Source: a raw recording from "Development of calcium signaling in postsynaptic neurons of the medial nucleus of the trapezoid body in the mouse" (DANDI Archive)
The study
The MNTB is an auditory brainstem relay of glycinergic neurons, each driven by a giant glutamatergic synapse, the calyx of Held. The authors image calcium in slices from mice aged one day to three weeks, spanning hearing onset at about day 12, while giving transmitter receptor agonists or trains of electrical stimuli.

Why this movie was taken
It is one of many raw recordings made to compare ages and stimuli, not chosen for what it shows. Slice from a male mouse at postnatal day 8, given electrical trains (the attached analysis lists 10, 50 and 100 Hz); stimulus times are not stored. Left: widefield GCaMP fluorescence (brighter when calcium rises), fixed contrast, no bleaching correction. Right: dF/F against each pixel's running 40 s median after removing a linear trend; black -4.2%, dark grey no change, white +12.7%. Slow or sustained changes are therefore suppressed on the right. Paired light and dark edges there suggest movement; bands or uniform shifts may be optical. Two raw frames are averaged per frame, about 2 s apart, 0 to 296 s; pixels binned 3x3. No motion correction. Scale not recorded; view may be rotated or mirrored. No cells are labelled.

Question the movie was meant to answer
Does calcium in MNTB cells at this age change during electrical stimulus trains, and if so where and when?

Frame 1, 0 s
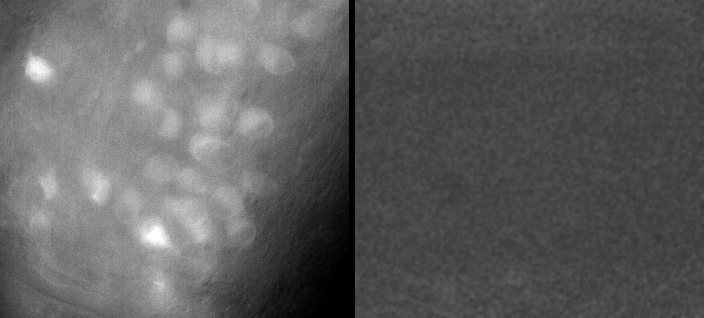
The principal neurons of the MNTB lie here as a loose cluster of round somata, the globular shape expected of cells built around one huge input. Each is normally driven by a calyx of Held, which wraps the soma and releases enough glutamate to fire it nearly one-for-one; the neuron then sends glycinergic inhibition to other auditory brainstem nuclei. At postnatal day 8 the calyx has formed but hearing has not begun, so in life its activity comes from spontaneous bursts originating in the cochlea. Electrical trains will stand in for those bursts. From other work, calcium could enter through voltage-gated channels opened by spikes, through NMDA receptors and some AMPA receptors, or come from stores via metabotropic glutamate receptors; GCaMP reports only the sum.

At this moment the neurons appear to be at rest: the dF/F map is near-uniform, with no cell-shaped rise. Resting GCaMP differs between cells. Several somata have a paler centre or brighter rim, probably indicator kept out of the nucleus, while a few glow intensely, through high expression, or possibly high resting calcium in stressed cells. The brightness alone cannot separate these, nor show which cells still have a connected calyx.

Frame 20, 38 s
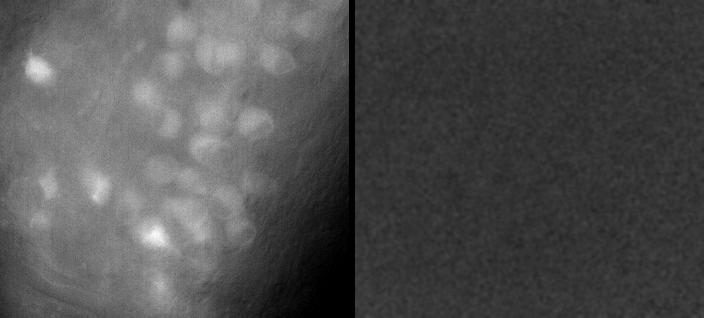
The MNTB neurons stay quiet through these 38 s: no soma, including the very bright ones, rises above its surroundings in dF/F. Quiet is plausible for a slice, because cutting it removes the cochlea, whose bursts would otherwise reach these cells through the calyces. Resting calcium also seems steady enough that no cell fluctuates visibly on its own.

The whole field dips slightly at 20 s and again now, and dark bands crossed its edges at 12 s; these ignore cell boundaries and are probably lighting or camera effects, not a fall in calcium.

The silence does not yet show that the synapses fail. A train may not have been given, its axons may not feed these cells, or a brief, weak transient could have decayed between the sampled moments. A train that recruits calyces should make individual somata brighten together, standing out from the tissue between them.

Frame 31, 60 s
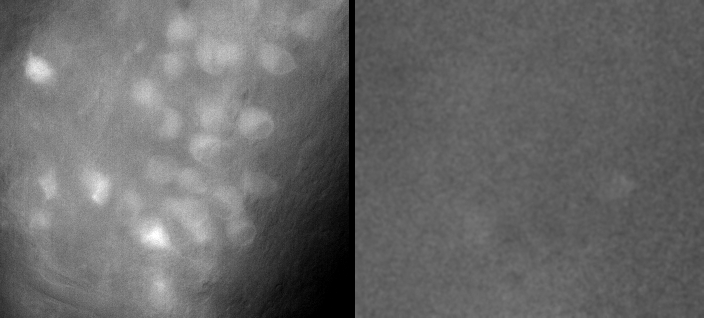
One MNTB neuron, on the outer side of the cluster, has raised its calcium. Its dim soma is indistinguishable at 56 s, only just above its surroundings in dF/F at 58 s, and clear at 60 s. The rise fits the start of a train whose stimulated axons include this cell's calyx, with spikes opening calcium channels, but spontaneous firing is not excluded by one event.

The tissue between cells rises with it, by about 2%, roughly twice any earlier field shift. It rises most on the side of the very bright cells and least at the sparsely labelled edge, more unevenly than the lighting dips do, so neuropil and out-of-focus cells are probably activated at the same moment. A diffuse patch beside the very bright lower neuron also stands out from about 58 s, at 60 s nearly as strongly as the outer soma; it lacks a cell outline and may be a deeper cell or local neuropil. Most other somata do not exceed the background, so they may lack a recruited axon or have responses too small to see.

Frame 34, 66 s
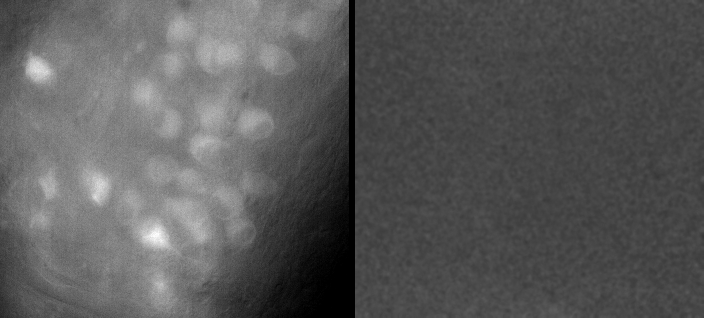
The outer MNTB neuron has recovered from its calcium rise: its soma is strongest against the surrounding tissue at 62 s, about half that at 64 s, and cannot be distinguished at 66 s. From its first trace at 58 s the rise lasts roughly 6 to 8 s, which would fit a brief burst of spikes, after which pumps, exchangers and mitochondria probably clear calcium while GCaMP unbinds it. Whether a train or spontaneous firing triggered it remains unknown.

The surrounding tissue also peaks at 62 s and then falls with a time constant of about 2 s, the same as the soma. Matching rise, peak and decay favour activated neuropil and out-of-focus cells over a lighting shift, although the dark edge bands at 64 s are optical. The diffuse patch beside the very bright lower neuron fades on the same schedule, so it was probably part of the same response. That bright neuron looks darker than the tissue at 60 to 62 s, but the tissue is not moving and the light added over the cell is about the same as beside it: its high baseline dilutes the change, and its calcium is not falling. No outlined soma other than the outer one clearly joined in.

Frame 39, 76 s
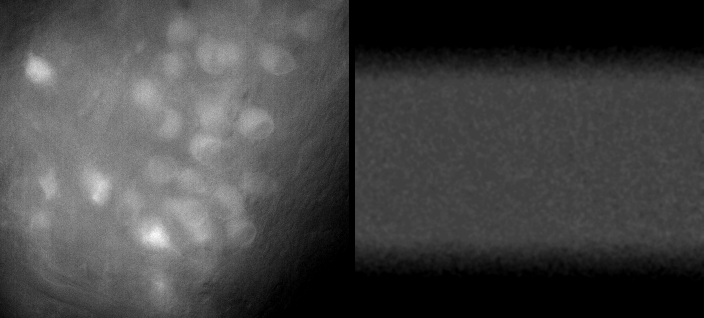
The MNTB neurons are back at rest, and the outer cell that responded at 60 s does not fire a second visible calcium transient. From 66 to 76 s no soma with a clear outline rises above its surroundings in dF/F, so that cell's brief response has not spread to its neighbours or led to sustained calcium entry.

A faint, diffuse patch at the lower margin of the field, beside the lowest bright neuron, looks slightly raised in dF/F at 70, 72 and 74 s. Its raw fluorescence does not rise, as a calcium increase would require; it stays level or dips a little, so the patch is probably produced by the running baseline and is not evidence of activity there.

The straight dark bands at 68 and 76 s cut across cells and empty tissue alike, so they are optical and hide any response at those margins. The central neurons remain readable and quiet.

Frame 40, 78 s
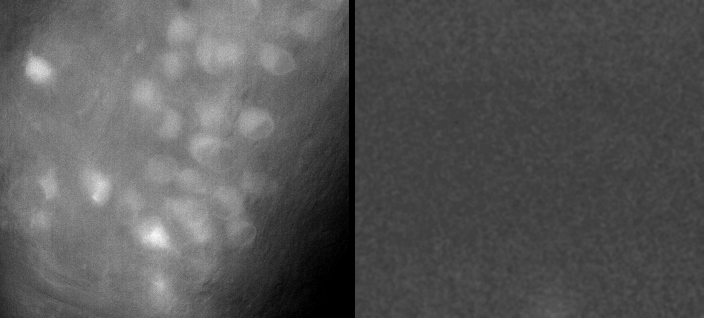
The MNTB somata remain at rest from 76 to 78 s. With the dark bands gone, the cells they hid can be read again, and none shows a soma-shaped rise in dF/F. The return of those margins is optical recovery, not calcium entry.

The faint patch beside the lowest bright neuron is visible again in dF/F at 78 s, in the same place as at 70 to 74 s. Its raw fluorescence is by now slightly lower than at 74 s, though, so it is not a prolonged calcium rise from sustained firing or store release. A slow local dimming, from bleaching or a small focus change around the lowest bright neuron, would distort the running baseline in this way. If a train was given in this interval, it evoked no detectable response in the clearly outlined neurons.

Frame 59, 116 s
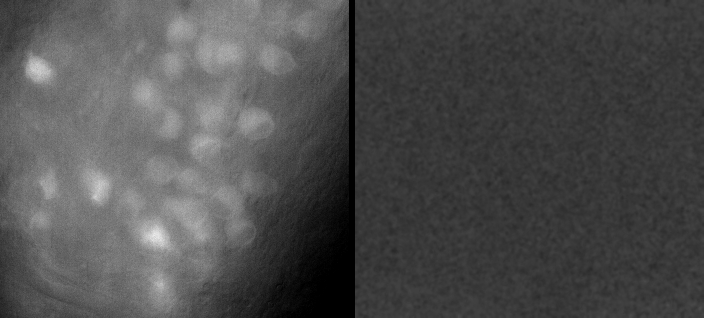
The MNTB neurons stay at rest through these 38 s. No outlined soma rises above its neighbours in dF/F in any 2 s sample, and the outer neuron that responded at 60 s does not respond again, so neither prolonged calcium entry nor a brief transient like the earlier one occurs in the readable cells. The very bright cells dim by a few per cent or less without any bursts, most likely bleaching, so whatever makes them bright is a lasting feature, such as high expression or a steady calcium load, rather than ongoing firing.

The region beside the lowest bright neuron keeps losing raw brightness while its faint dF/F patch disappears. This confirms a slow local dimming, from bleaching or focus, and not calcium clearance after a response. Optical bands hide that margin at several times between 90 and 110 s.

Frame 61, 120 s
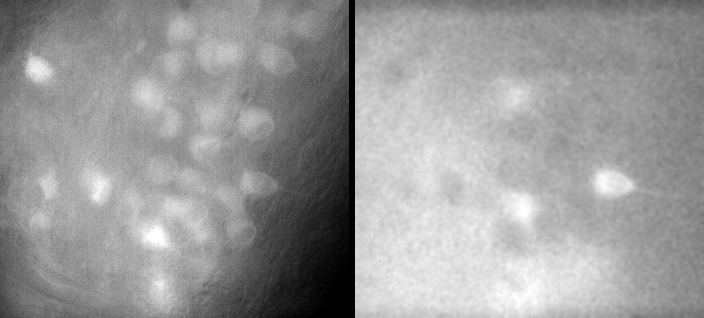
The MNTB neurons have abruptly raised calcium together, as expected if a train has just recruited some of their inputs. All is quiet at 118 s; by 120 s the same outer neuron that responded at 60 s rises about 4.5% above its surroundings in dF/F and brightens clearly in raw fluorescence. A thin process leaving its tapered end also lights up, an axon or dendrite, so spikes may be carrying calcium entry beyond the soma. Two further sites join: a broad patch beside an upper soma, and a compact, soma-sized one above the bright lower neuron. Both are slightly offset from the nearest outlined somata, so dimmer or deeper cells probably lie there.

The surrounding tissue rises by about 8%, many times more than any lighting shift so far, most strongly on the side of the very bright cells and toward the lowest one; neuropil and out-of-focus cells must be strongly active. The same uneven pattern appeared more weakly at 60 s, which makes that rise calcium too. The very bright cells and several central somata look darker than the tissue in dF/F, but the light added over most of them is no more than that beside them, so they show no detectable response of their own; missing recruited calyces or already high calcium could explain this.

The 60 s spacing and larger response suggest successive trains, perhaps at increasing frequency, but the stimulus times are unknown.

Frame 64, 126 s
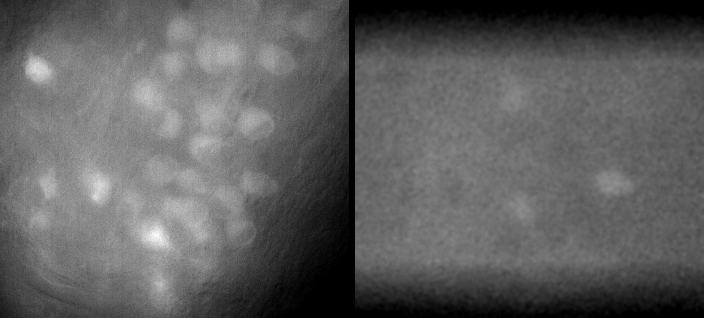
The responding MNTB neurons hold their calcium high for a few seconds, then clear much of it. The outer soma stays 4.5 to 5% above its surroundings in dF/F from 120 to 124 s, and the upper patch and the site above the bright lower neuron hold roughly steady too. By 126 s all three have dropped to about half or less, the outer one to 2.2%, and all are still distinct. This plateau and steep fall would fit sustained firing during a train that ends around 124 s, after which extrusion and buffering outpace entry.

The outer cell's process is clear at 120 and 122 s, weaker at 124 s and lost by 126 s while its soma keeps nearly half its signal; a thin process, with more membrane per volume, would be expected to clear faster.

No further outlined soma joins in, so the train probably recruits a fixed few inputs. The tissue signal follows the same course, holding at 8 to 9% and then dropping to 3% at 126 s, as neuropil and out-of-focus cells recover. The dark margins at 126 s are optical, but the fall is just as clear in the readable centre of the field.

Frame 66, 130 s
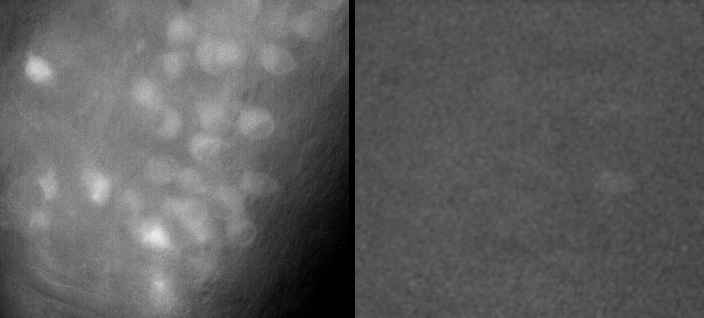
The MNTB neurons that responded are clearing the rest of their calcium, with the outer neuron finishing last. That soma falls from 2.2% above its surroundings in dF/F at 126 s to 1.5% at 128 s and 0.9% at 130 s, still as high as its whole response at 60 s. The upper patch and the site above the bright lower neuron, at about half their peak or less at 126 s, are faint at 128 s and close to lost by 130 s.

The outer cell's longer visibility needs no special mechanism: it rose highest, so similar clearance would leave it visible longest. A larger calcium load, slower extrusion or a few extra spikes are also possible, and GCaMP's own unbinding contributes.

The tissue between the cells fades over the same samples, from about 3% to 1.3%, and keeps the uneven pattern it had at its peak. That fits neuropil and out-of-focus cells recovering alongside the somata better than a change in lighting. No soma brightens again, so the response is ending without visible rebound firing or sustained calcium entry.

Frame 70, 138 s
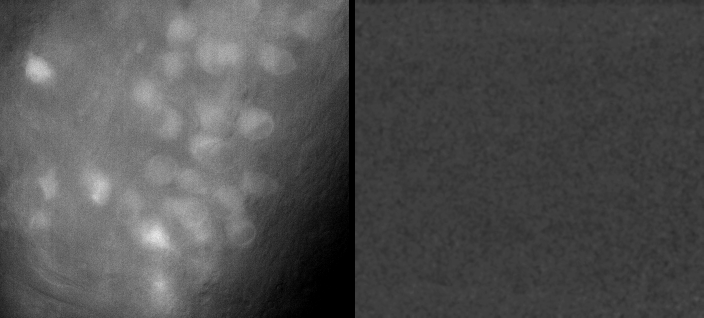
The outer MNTB neuron nearly completes its recovery, and the other outlined cells are at rest. Its soma is still distinct in dF/F at 130 and 132 s, weaker at 134 s, and a fading trace at 136 and 138 s. Its calcium signal therefore outlasts the high phase at 120 to 124 s by about 14 s: a steep early fall, then a slow tail with a time constant of about 5 s. Half-decays of roughly 0.1 to 2 s have been reported for GCaMP6 in mouse cortex (PMC4177405), so if this indicator is similar, the tail probably reflects calcium handling, perhaps mitochondria returning calcium they took up, more than the sensor; its variant and the slice temperature are unknown. The tail also outlasts the whole visible response at 60 s, consistent with a larger calcium load this time.

The tissue settles toward its running baseline with the same time constant of about 5 s, and at 134 s its remaining signal still shows the uneven pattern of the response. This favours neuropil and out-of-focus cells clearing calcium too, with lighting adding only small jitter. No soma visibly fires again.

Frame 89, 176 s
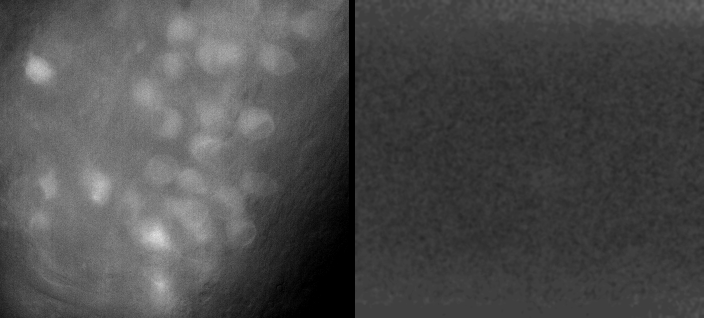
One central MNTB neuron has begun a slow calcium rise of its own, while the cells that responded at 120 s stay at rest. From about 164 s a clearly outlined central soma brightens gradually over its neighbours, and by 176 s its raw fluorescence above the surrounding haze has grown by about 40%. The change fills its outline and the cell does not shift, so movement is unlikely. It had shown no response of its own at 60 or 120 s, and the tissue between cells stays flat, so this looks spontaneous and unlike the abrupt, shared responses. Slow firing, release from stores through metabotropic receptors, or progressive loading of a stressed cell could each do this; in striatal slices, spontaneous neuronal calcium rises of tens of seconds persist without spikes and come mainly from stores (PMC3893197). The running baseline reduces it in dF/F, where it is only a faint soma.

The outer neuron loses its last trace by about 142 s and shows no second peak, so its clearance has kept pace with the earlier load. The bright margins at 170 s are optical and follow dark bands between 150 and 168 s, which probably pulled the local baseline down. If trains come every 60 s, as 60 and 120 s suggest, the next is due near 180 s.

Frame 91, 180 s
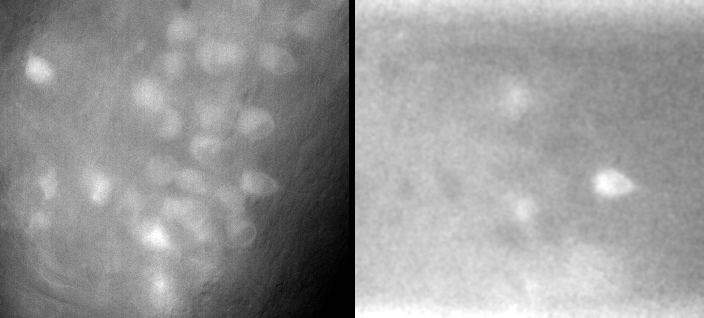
The same MNTB sites have raised their calcium again, close to the predicted 180 s, which makes a regular stimulus train much more likely than spontaneous firing. The outer neuron, the upper patch and the site above the bright lower neuron are already raised at 178 s. All three stand out at 180 s, the outer one strongest at about 5% above its surroundings in dF/F, with its tapered end and the start of its process included. Because the same sites return, the train probably reaches a fixed few intact calyces. The climb across two samples could mean calcium building up with each spike, or simply that the 178 s average caught the train's start.

The central soma that was rising at 176 s is still raised at 178 and 180 s, but the train adds little to it: its brightness above the haze climbs only slightly more. Its slow rise began at least 10 s before the train, so it probably has a separate cause.

The surrounding tissue rises in step, to about 7%, most toward the lower margin, as neuropil and out-of-focus cells are recruited; the margin bands are optical. The bright cells look darker than this tissue because of their high baseline. Three events would fit the three listed frequencies, but their order is unknown.

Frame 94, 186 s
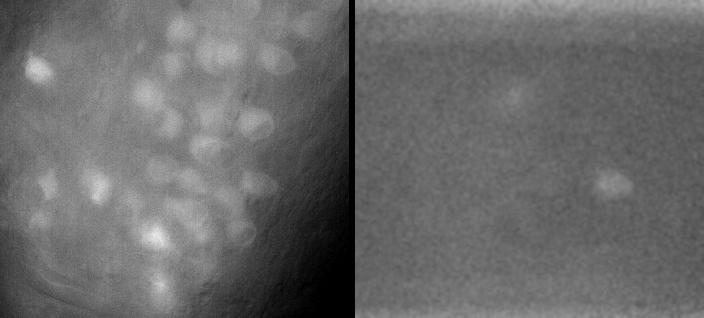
The responding MNTB sites are now clearing calcium, but not together. The site above the bright lower neuron peaks at 180 s, has about half that signal at 182 s and a third at 184 s, and is nearly lost by 186 s, whereas the upper patch is still well raised at 184 s and about half its peak at 186 s. The outer neuron stays above 4% in dF/F at 182 and 184 s, then falls to about 2% at 186 s, again finishing last.

The early drop-out is new: at 120 s that lower site stayed high alongside the outer neuron for 4 s. One guess is that its calyx or its spikes failed partway through this train, since in other work calyces depress and spikes increasingly fail during prolonged activation (PMC13197447). A smaller calcium load or faster clearance would look similar, and the unknown train frequency leaves this open.

The tissue signal, 7% at 180 to 182 s, also begins to fall before the outer soma, reaching 5% at 184 s and 2.5% at 186 s, so many unseen elements probably stop early as well. The central soma that rose before this train is fading too, though it remains slightly brighter than before. No new outlined soma joins in.

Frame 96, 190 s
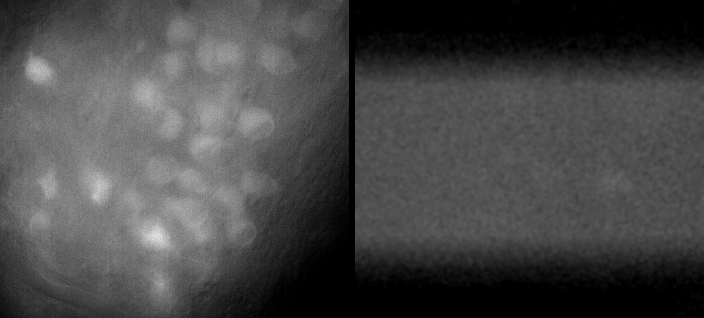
The outer MNTB neuron is well on the way to rest, clearing its calcium on much the same schedule as after the previous response. Its soma is distinct in dF/F at 186 s, clearly weaker at 188 s and under 1% above its surroundings at 190 s, when it is also dimmer in raw fluorescence. Its tail has a time constant of about 5 s, as it did about 60 s earlier, so its pumps, exchangers and buffers probably handle repeated loads without obvious fatigue, with GCaMP unbinding setting part of the pace.

The upper patch fades too, to about a third of its peak at 188 s and only a trace by 190 s. The central soma that began rising before the train keeps a faint excess, so its slower event outlasts most of the evoked one.

The tissue between the cells falls with them. No other cell rises or fires again. The abrupt dark margins at 190 s are optical and hide the cells there, including the lowest bright neuron, whose recovery cannot be judged.

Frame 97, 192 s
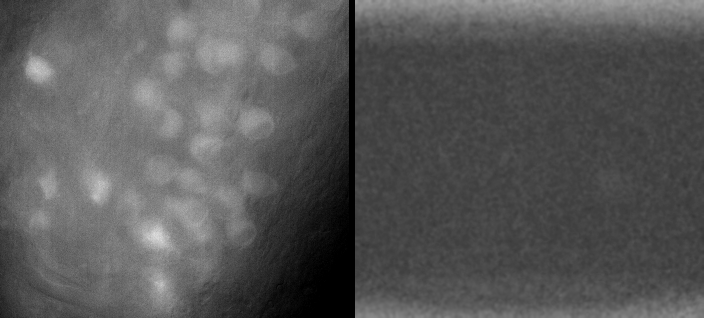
The outer MNTB neuron is at the very end of its calcium recovery: its soma is at most a trace above the surrounding tissue in dF/F at 192 s, about as far along as at the same delay after the 120 s response. That slow last stage is probably a small residual load being extruded or released back from mitochondria, with GCaMP unbinding adding to it. Its contrast with neighbouring tissue is the useful measure here, because the whole field dims evenly between 190 and 192 s, even where there are few cells, which points to lighting rather than calcium leaving every cell at once.

No other outlined soma rises, and the upper and lower responders show no rebound. The margins switch from dark to bright within one sample and ignore cell boundaries, so this is optical, not neuropil firing. The lowest bright neuron shows no soma-shaped signal now, but it lies near that band, so its recovery remains uncertain.

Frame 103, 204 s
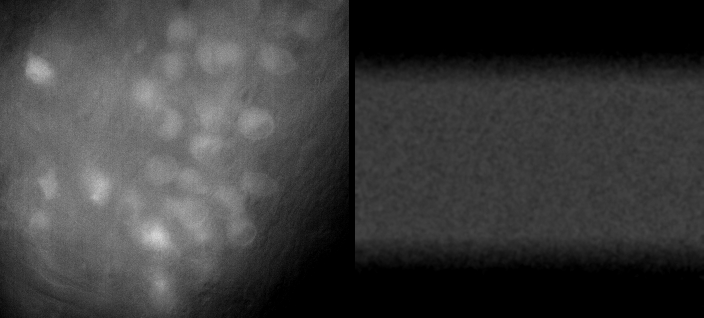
The outer MNTB neuron has finished clearing its calcium and, with most other readable cells, is back at rest. Its soma is still a trace above the surrounding tissue in dF/F at 192 and 194 s, is marginal at 196 s, and cannot be distinguished from 198 s onward. That is about 18 s after the 180 s rise, close to the recovery time after the 120 s response, so two successive loads left no visible difference in how completely the cell recovers. A small residual load below the noise would not be seen.

The central soma that rose before the last train is also settling: its brightness over the surrounding haze declines gradually across these samples, almost to its earlier level. Its event has therefore lasted some 40 s, much longer than the evoked responses, and its return to baseline argues against a lasting focus change.

No outlined soma rises again between 196 and 204 s, sampled every 2 s, so brief spontaneous transients are not frequent, which supports stimulation as the trigger for the fast, shared responses. The deep dark bands at 204 s are optical and hide cells near the margins. A further response near 240 s would show whether trains continue beyond three.

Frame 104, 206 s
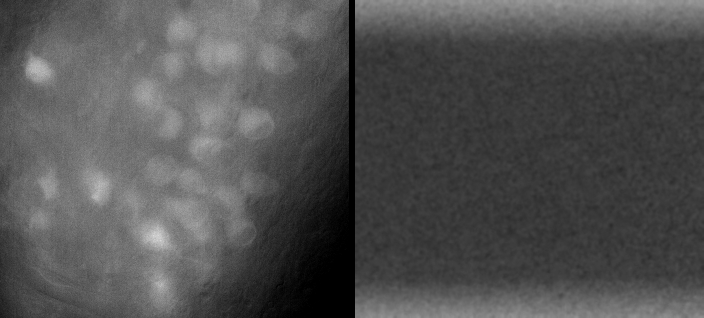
The MNTB neurons remain at rest from 204 to 206 s. No soma-shaped rise appears in dF/F, and the outer neuron that responded to each presumed train matches the tissue around it. With nothing driving their calyces, the cells appear to hold calcium steady, and no late rebound follows the 180 s response.

The margins switch from deep dark to bright in one sample, straight across cells and nearly empty tissue alike, so this is optical rather than neuropil firing. It lets the upper and lowest cells be read again, though less reliably: none shows an outlined rise within the bright bands, but a small response there could be masked. The slight, even darkening between the bands also ignores cell boundaries, so it is not evidence of calcium leaving the neurons.

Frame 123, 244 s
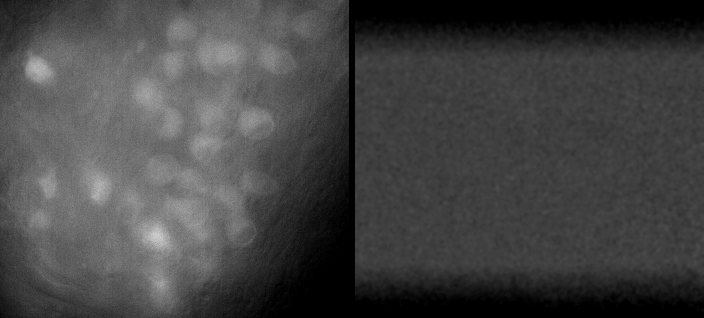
The MNTB neurons give no train-like response near 240 s, when a 60 s rhythm would have brought one. The outer neuron matches the tissue around it in dF/F in every sample from 236 to 244 s, and the tissue itself stays flat, so even a response as weak as that at 60 s should have shown. The simplest reading is that stimulation stopped after three trains, which would fit the three listed frequencies. Failure of the calyx to drive the cell is possible but less likely, given its full recovery after 180 s.

The upper patch does something different: from about 234 s it brightens slowly over its surroundings, reaching a small maximum near 242 s, in the same place as its response to the trains but several times weaker. The gradual onset, before 240 s and without any rise in the outer neuron or the tissue, suggests a slow spontaneous calcium rise in that one site, like the central soma's before the third train. Store release or slow firing could cause it; the movie does not say which.

No other readable soma rises between 206 and 244 s. The margins' changes between bright and dark are optical and hide cells lying in them, including the lowest bright neuron.

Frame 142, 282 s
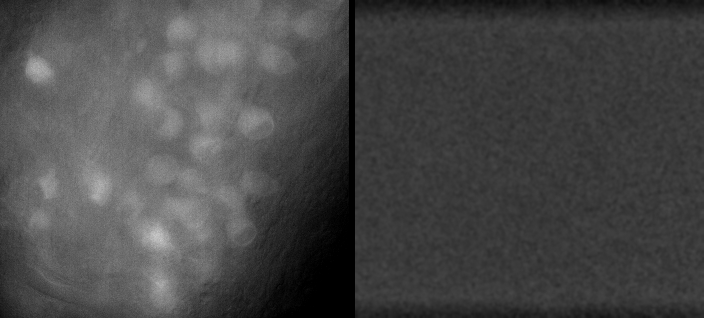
The MNTB neurons show no train-like response from 244 to 282 s, but two of the sites that answered the trains change slowly on their own. The upper patch, at its small maximum near the start, fades gradually and is most of the way down by 282 s. The site above the bright lower neuron brightens from about 248 s to a maximum near 260 s, then slowly falls, still slightly raised at 282 s. These rises take around 10 s or more, decay over tens of seconds, come at different times and leave the tissue between the cells flat, so they are probably local, spontaneous calcium events and not synaptic drive arriving together. They hardly appear in dF/F, where the running baseline absorbs slow changes, and are seen in raw fluorescence against the surrounding haze. Slight focus drift cannot be wholly excluded for such small changes.

The outer neuron shows none of the faint tail it still had 10 s after the 120 and 180 s onsets, so no comparable response began at 240 s, and it stays quiet in every 2 s sample. The very bright cells dim a little further, as bleaching would cause, without any sign of firing. The slight, even darkening at 282 s is probably lighting, not calcium loss.

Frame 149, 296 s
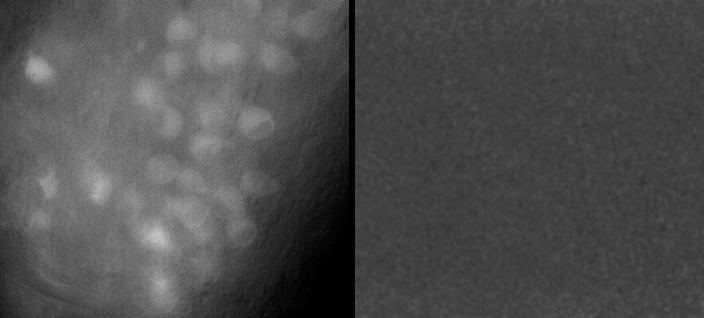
The MNTB neurons end the recording near rest. From 282 to 296 s no outlined soma rises above its surroundings in dF/F, and once the optical bands clear at 286 s the upper and lowest cells are readable and quiet too. The small slow rises in the upper patch and above the bright lower neuron have almost subsided. With samples about 2 s apart, a transient like the outer neuron's at 60 s should have shown.

Over the whole movie, calcium does change at this age, in two ways. Three brief events near 60, 120 and 180 s involve the outer neuron and the tissue between cells together, joined the last two times by an upper patch and a site above the bright lower neuron. Their regular spacing makes electrical trains the probable trigger, acting through a few intact calyces, though which frequency came when is unknown. Smaller, slower rises lasting tens of seconds also occur singly, in a central soma from about 164 s, the upper patch from 234 s and the lower site from 248 s; these are probably spontaneous. Most other somata probably lacked a recruited input, or responded too weakly to detect. The movie cannot say whether calcium entered through spike-opened channels, glutamate receptors or stores.

